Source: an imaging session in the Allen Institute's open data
# When a mouse stops working, two groups of inhibitory neurons take turns in its visual cortex

Seventeen minutes into an hour of training, this mouse stopped doing its task. The pictures kept changing for another 44 minutes, and it answered 2 of 272 changes. Averaged together, the inhibitory neurons in its visual cortex were as active as ever: their fluorescence stood 16% above baseline before and 16% after.

That steady average hid a large exchange. Two intermingled groups of cells began to take turns, one ruling long lulls and the other taking over for up to a minute and a half at a time. Through all of it the same population kept reporting what was on the screen, almost without error, to an animal that no longer acted on it.

## The cells and the task

Inhibitory neurons set when, and how strongly, the excitatory cells of cortex fire. Other work divides them into families. Parvalbumin cells inhibit cell bodies, somatostatin cells inhibit dendrites, and VIP cells mainly inhibit other inhibitory cells. Layer 1, just under the surface, has its own kinds, including neurogliaform cells, which act on the dendritic tips of deeper neurons.

Here all these families carried the calcium indicator jGCaMP8s, with no label to tell them apart. A two-photon microscope followed 780 cell bodies in the primary visual cortex of a five-month-old female, about 11 times a second. They lay in eight planes, each 400 µm wide, from 32 to 312 µm deep, covering layer 1 and layer 2/3. Activity is given as fluorescence above each cell's baseline, and a "point" is one percent of that baseline.

The mouse was at the first stage of a change-detection task. In this protocol a stationary striped grating stays on the screen, and a lick just after it turns by a right angle earns water (Garrett and colleagues, 2020). Licking too early postpones the change, and ten misses in a row bring a free drop. Four gratings appeared, at 0°, 90°, 180° and 270°. Gratings half a turn apart share an orientation and should differ only in where the bars fall.

While working, the mouse licked within a second of 40 of 55 changes (73%), against 32% at comparable moments without a change. Its median reaction time slowed from 0.40 to 0.71 s before it stopped, which suggests waning thirst or interest. Licks are the only behaviour available here. Without running speed or pupil size, every statement about arousal is an inference.

## Two groups take turns

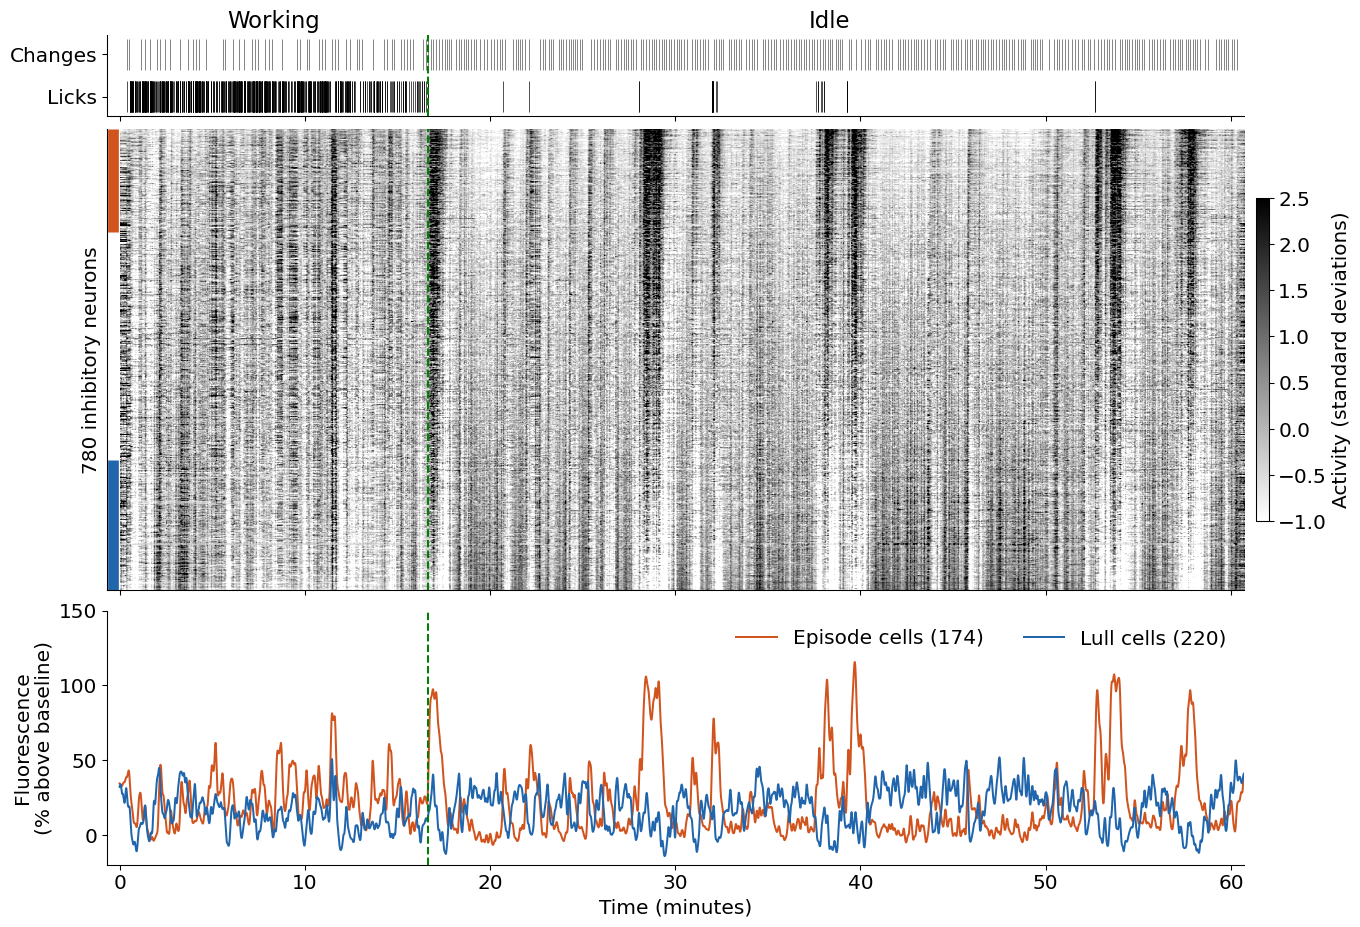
The strongest pattern in the population was for nearly all cells to rise and fall together, and it held 26% of the second-by-second variance. The next strongest, with 15%, was a seesaw. On one side were 174 "episode cells" (22%) and on the other 220 "lull cells" (28%), each correlating with the seesaw by more than 0.3. They form the ends of a continuum, with half the population in between.

Once the mouse was idle (right of the dashed line), the swings grew about 1.7 times wider. Episodes filled about a fifth of the idle time, and the twelve longest lasted 13 to 89 s, with no regular rhythm. Between lulls and episodes, the episode cells climbed from 5% to 63% above baseline while the lull cells dropped from 32% to 2%. The exchange was slow, and brief surges still lifted both groups together. Averaged over several seconds, the two groups correlated by −0.5 in the idle mouse but by +0.2 during work, when their shared activity outweighed the seesaw.

Each cell kept its side. All 420 cells that took a clear side in the first half of the idle period leaned the same way in the second. The arrangement was already present, less sharply, during work. A cell's side said almost nothing about that of its nearest neighbour, typically 21 µm away.

The seesaw belongs to the cell bodies. Their raw brightness changed by a median of +18% and −10% in the two groups, while the surrounding mesh of fibres, the neuropil, changed by 2% or less. A shift of focus is also a poor explanation. Cells slipping out of focus should show smaller visual responses, yet lull cells responded more strongly when they were dim (8.6 against 5.9 points).

The likely cause is arousal. Bugeon and colleagues (2022) found that inhibitory subtypes in this area lie along a continuum from rest-preferring to arousal-preferring. The order matches their expression of inhibitory and excitatory receptors for acetylcholine, so one chemical signal could push neighbouring cells in opposite directions. If that applies here, a change of state alters which cells supply inhibition, and so probably which parts of the circuit receive it.

Whatever the episodes were, they were not returns to work. One of the largest began within seconds of the last working lick, as the episode cells leapt from 22% to 95% above baseline. The 32 stray licks of the idle period came in seven clusters, and after every cluster the seesaw stood in the top quarter of its range (p = 0.004 against shifted times). But 92 idle changes arrived with the seesaw tipped further toward the episode cells than was typical during work, and the mouse ignored 90 of them. Work occupied a narrower band, short of both extremes. A fair guess is that the idle mouse alternated between drowsiness and restless movement.

## The top of the cortex sides with the lulls

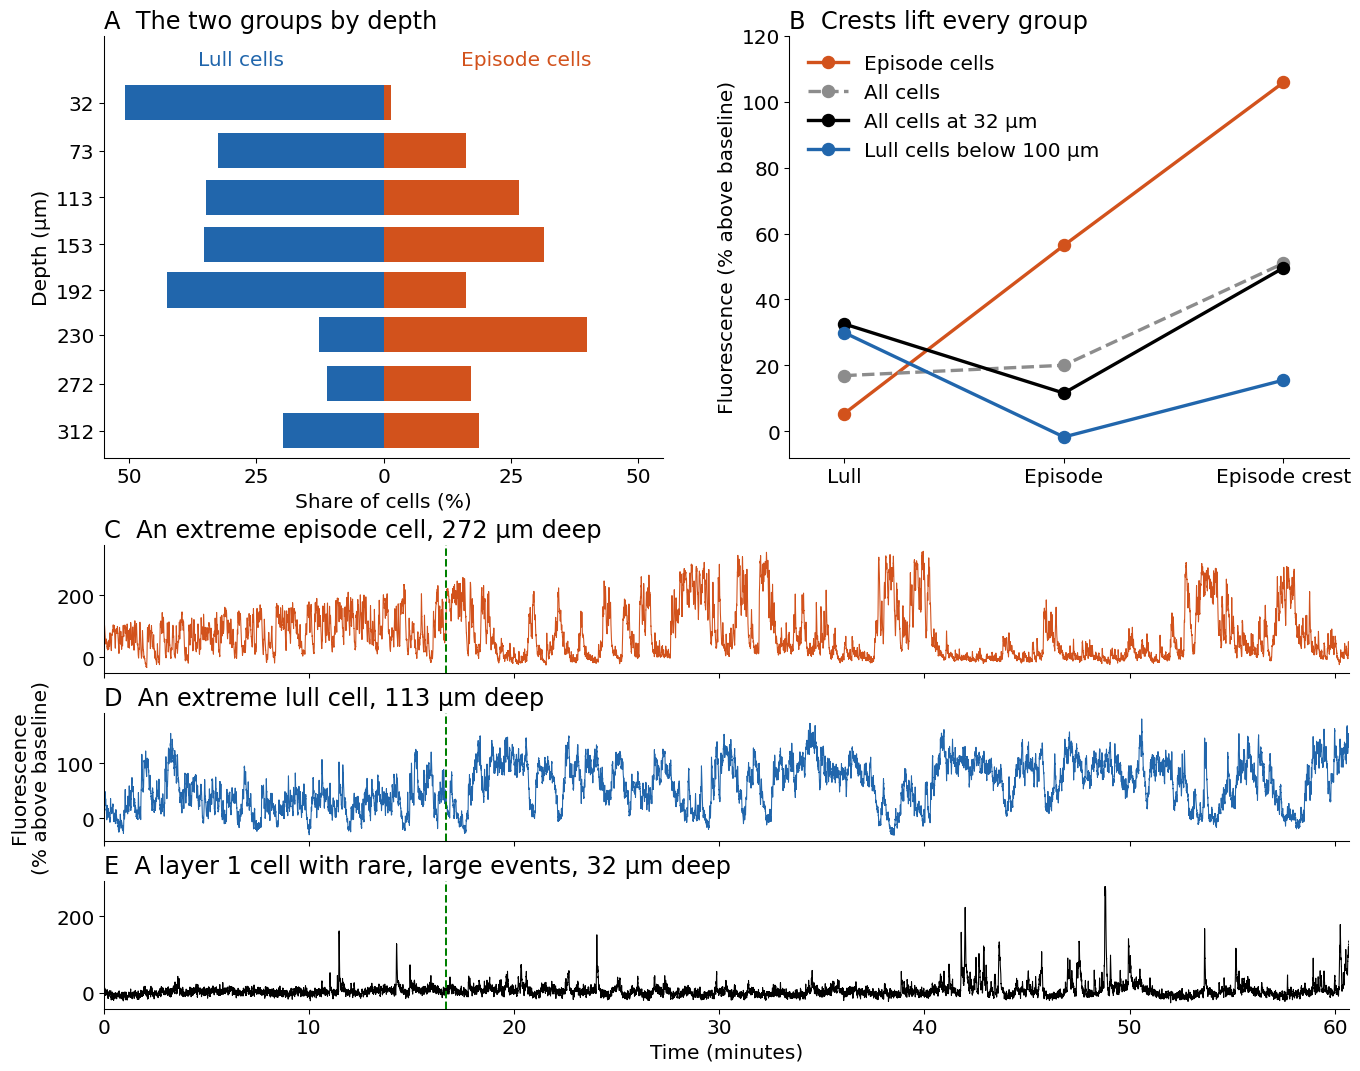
Lull cells made up 38% of the population above 200 µm and 14% below. The topmost plane, in upper layer 1, was the most lopsided: 35 of its 69 cells were lull cells, and just one was an episode cell (A). Episode cells were commonest at 230 µm, where they made up 40%.

Some neurogliaform subtypes are known to prefer rest and others running (Bugeon and colleagues, 2022). One guess is that the top plane is rich in the resting kind. If so, their hold on the dendritic tips of deeper neurons would ease as an episode sets in.

These cells did not stay quiet throughout an episode, however (B). They averaged 33% above baseline in lulls and 11% in ordinary stretches of an episode. At the crests, the 3% of idle time when episode cells were most active, they rebounded to 50%. The rebound was part of a surge through all depths, in which 729 of the 780 cells rose and the population average went from 20% to 51%. Of 157 lull cells below 100 µm, 152 also fell and then rose, though on average they regained only about half their loss. The seesaw and the shared rise and fall, simply added together, account for most of this course, so it needs no circuit peculiar to layer 1.

A few cells were extreme. One at 272 µm behaved almost like a switch, going from 12% above baseline in lulls to 203% in episodes (C). One at 113 µm mirrored it, going from 104% to 15% (D). A layer 1 cell was nearly silent except for 15 events that at least doubled its fluorescence, nine of them within the long quiet stretch between minutes 41 and 50 (E). Another layer 1 cell, 200 µm away, had only four such events, each within about five seconds of one in the first cell. All four came while the whole plane was highly active, so these may be cells that answer only the peaks of a common input.

## A change still arrives, and then quiets the episode cells

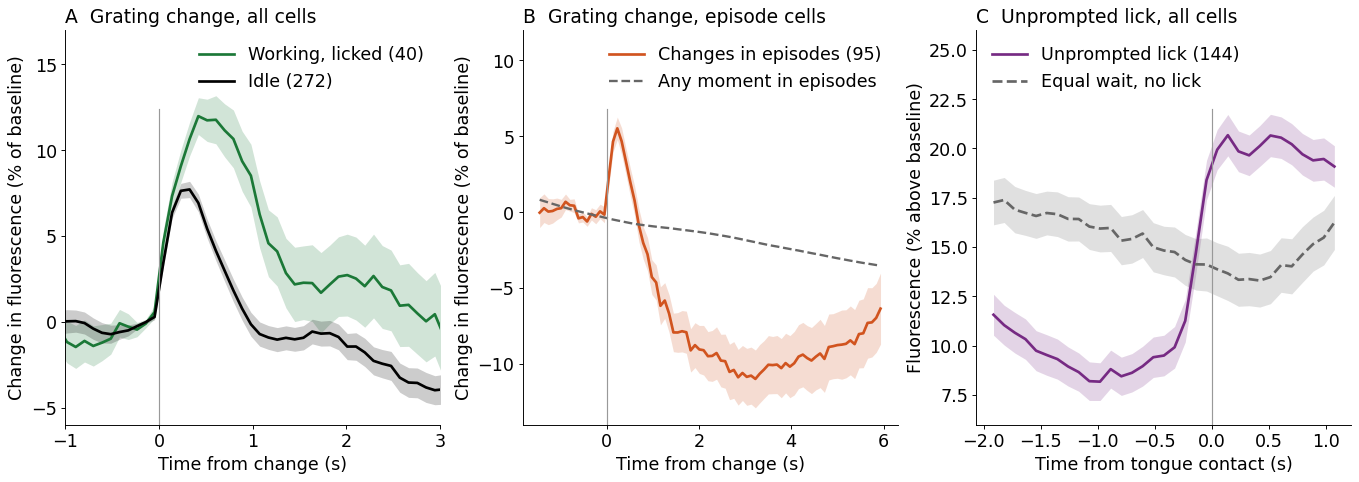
In the idle mouse, a change of grating excited 575 cells (74%, or 57% with the neuropil subtracted in full) and suppressed 15 during the first half second. The population began to rise within about 50 ms and peaked at 8 points after 0.3 s (A; shading shows standard errors). Responsive cells grew commoner with depth, from 53–59% in the top three planes to 92% at the bottom. That fits a drive ascending from layer 4, the main recipient of visual input from the thalamus, although the four deepest planes were also imaged with a separate, stronger beam.

Quitting left this first response largely intact. Over roughly the first quarter second it measured 7.0 ± 0.8 points for answered changes and 5.8 ± 0.3 for idle ones, a difference within chance (p = 0.15). It did not fade over the idle period. From that quarter second alone, the population distinguished a change from no change on 95% of held-out idle trials.

The two conditions parted later. Between 0.5 and 1 s, answered changes held 10.5 points and idle ones 2.5. The cells carrying this extra activity were largely those that also rose with licks made without any change (correlation across cells, 0.79). Most of what looks like an effect of engagement therefore probably accompanies the act itself. The failure to respond seems to lie beyond this early visual signal, although excitatory cells were not recorded.

The brief excitation gave way to a longer fall. Two to four seconds after an idle change, 377 cells (48%) were reliably below their earlier level and only 58 were above it. The fall was greatest in active episode cells. In and around episodes, they lost 10 points, against 2 expected from an episode's natural decline (B; p < 0.001). Lull cells lost only about 2 points more than expected, whether in lulls or in episodes. Dimming by increased blood flow might explain that small loss, but not the gap between intermingled neighbours.

One might expect a sudden visual event to rouse cells that seem to follow arousal. Here it usually turned them down for several seconds. VIP cells are known to be active during locomotion, suppressed by high-contrast gratings and inhibited by somatostatin cells (Millman and colleagues, 2020). A fresh grating could recruit that inhibition until the circuit adapts. Alternatively, the mouse may have paused its movements at each change.

One set of changes had the opposite effect. Water deliveries are not in the record, but the rule of ten misses predicts a free drop at 24 of the idle changes. Two to four seconds after these, the episode cells had risen by 13 points, against a fall of 5 after the other 248 (p < 0.001). The drop, or the sound of its delivery, probably stirred the mouse, although it did not lick. None of the long episodes began within ten seconds of such a change.

## Inhibition surges before the tongue arrives

While working, the mouse began 148 bouts of licking with no change in the previous four seconds or the next one. Around these unprompted licks, 649 cells (83%) rose and 26 fell. The population climbed by 12 points, more than it did when the whole grating turned in front of the idle mouse.

The steep rise began about 0.3 s before the tongue touched the spout, was half complete at 0.15 s before, and was nearly over at contact (panel C above, for the 144 bouts with a matching wait). Neither touch nor water can have started it. Both sides of the seesaw took part. In 82% of cells the cell body gained more light than its surrounding neuropil, though in proportion to their brightness the two rose about equally.

The surge started from a low level. About a second before a lick, the population sat 7 points below its level during equally long waits that did not end in a lick. About half the surge made up that deficit. Most of the gap was already there three seconds before contact, so licks tended to come out of quiet spells. Perhaps the mouse tried the spout mainly when it was sitting still.

Activity ending about 0.1 s before contact distinguished a coming lick from a continued wait in 76% of held-out cases, where chance is 50%. Part of this reflects the slower state, since activity 1.5 to 2 s before contact already gave about 65%. Just before contact, twenty random cells gave 65% and a hundred gave 72%. The signal is widespread but redundant, so adding cells helps little.

The surge was not simply a copy of the visual response. The two patterns correlated by only 0.43 across cells, although each repeated itself at better than 0.8. Of the 205 cells that changes did not excite, 68% joined in. A movement-related input from outside visual cortex is the probable source. Such inputs exist: one from the pulvinar nucleus of the thalamus reaches this area before eye movements (Miura and Scanziani, 2022). But the jaw, body and eyes can all move before the tongue lands, so the lead does not show that these cells help to decide.

## The population holds the picture, down to its bars

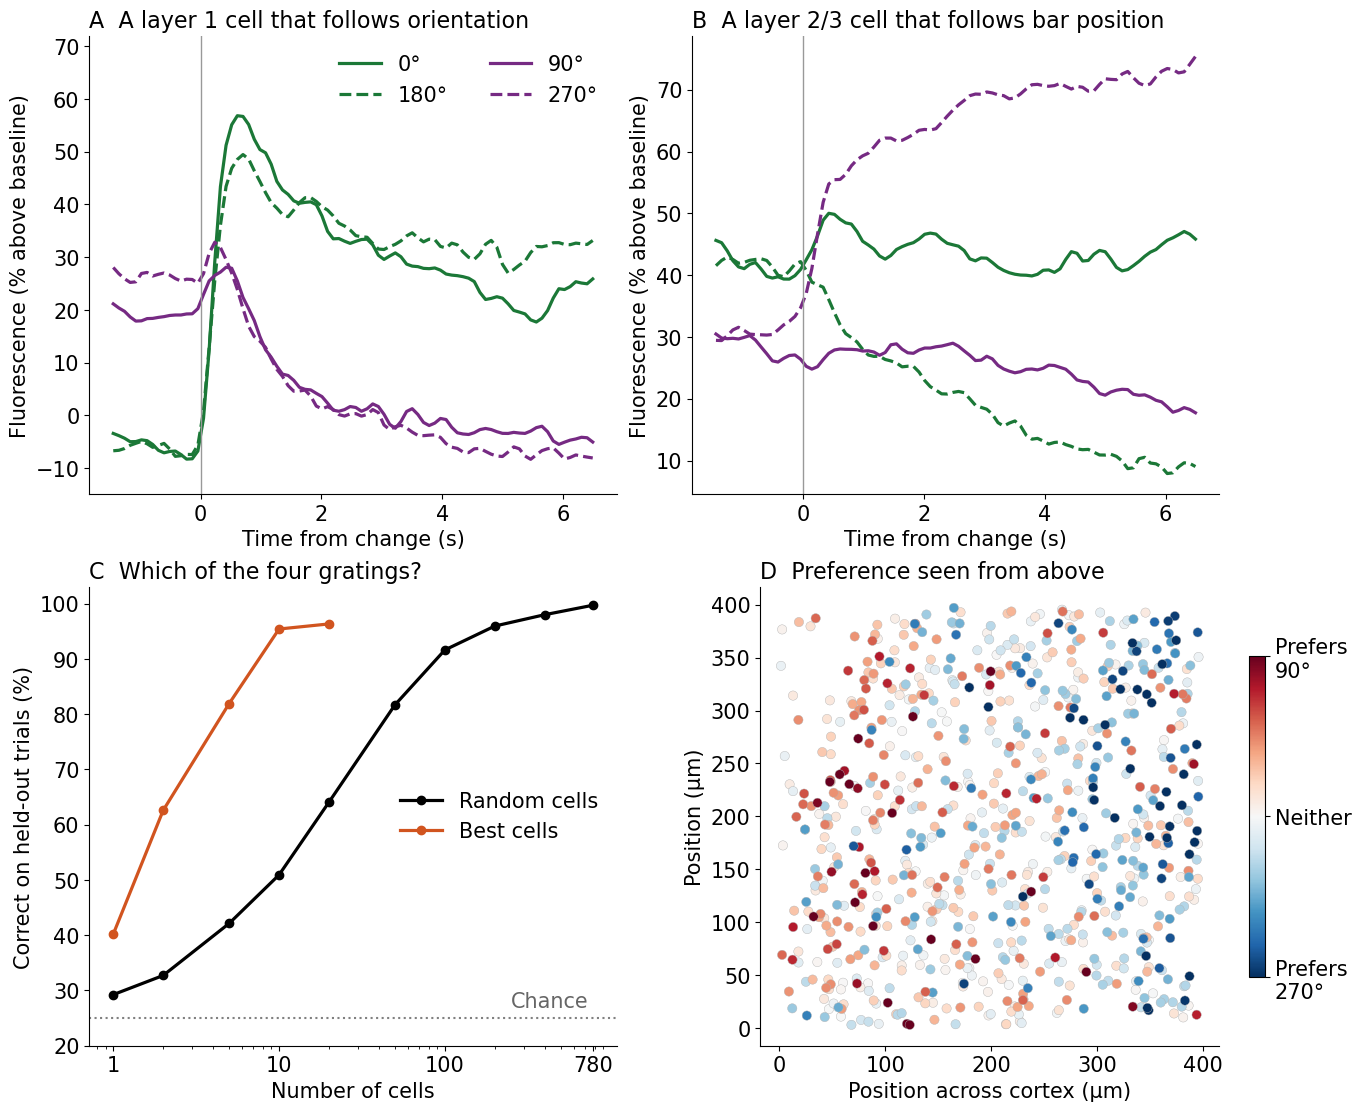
Long after the burst had passed, the inhibitory cells still carried the identity of the motionless grating. Four to six seconds after a change, 421 cells (54%) differed among the four gratings. Most did so faintly, with the grating explaining 3% of the median cell's variation between trials.

Together they were nearly infallible, identifying the grating on 325 of 326 held-out trials. Ten random cells gave 51% correct, fifty gave 82% and a hundred gave 92%, against a chance level of 25% (C). Ten of the best cells, chosen on separate trials, gave 95%. Removing all activity that each cell shared with its neuropil left the full population at 99%.

The pattern lasted. All 50 gratings that stayed on for more than 15 s were still correctly identified at 13 to 15 s. A readout learned from the idle mouse was right on all 55 working trials. The seesaw did disturb it somewhat: readouts learned from fewer trials on one side scored 78–85% on the other, though they still got orientation right 97% of the time.

Bar position mattered about as much as orientation, although the task never rewards it. Gratings half a turn apart evoked patterns as different as those of the two orientations. The most selective cell of all, surprisingly in layer 1, followed orientation and largely ignored position (A). Another of the most selective, at 192 µm, stood 71% above baseline for the 270° grating and only 22% for the 90° grating of the same orientation (B). Such cells probably inherit sustained input from neurons that signal light or dark at a particular place.

These preferences formed a coarse map (D), unlike the finely mixed seesaw. In a 100 µm strip on one side of the field, 71% of cells preferred 90° to 270°. In the opposite strip, 27% did. The gradient had the same direction in both halves of the session and in all eight planes, though it was faint at the top and bottom. It was strongest from 113 to 230 µm deep, where preference and position correlated by 0.53 to 0.66.

The neuropil showed the map more smoothly, with a correlation of 0.8. Removing that contribution reduced the cells' overall correlation from 0.39 to 0.28, or to about 0.1 when everything shared with the neuropil was discarded. Yet the gradient was about 1.7 times steeper in the cell bodies, so stray light from the fibres is unlikely to be its whole source.

The simplest explanation is that the bars are laid out on the cortex's map of visual space, and inhibitory cells pool the activity around them. One result goes against it. Bars at right angles should give gradients at right angles, but the weaker gradient for 0° against 180° ran along the same axis. Mouse visual cortex also contains patches favouring light or dark (Tring and colleagues, 2022), which might contribute, though those are smaller than this gradient. Receptive fields were not mapped, so the question stays open.

## What this session adds

In this one mouse, the same inhibitory population carried three kinds of signal with different layouts. Brief surges at changes and licks swept up most cells. A slow seesaw divided immediate neighbours and varied with depth. A faint, steady signature of the grating varied across the cortical surface. When the animal gave up, the surges at changes grew briefer, the seesaw widened, and the signature remained. Identifying these cells' molecular types would test the main guess made here, that a cell's side of the seesaw is set by the kind of inhibitory neuron it is.

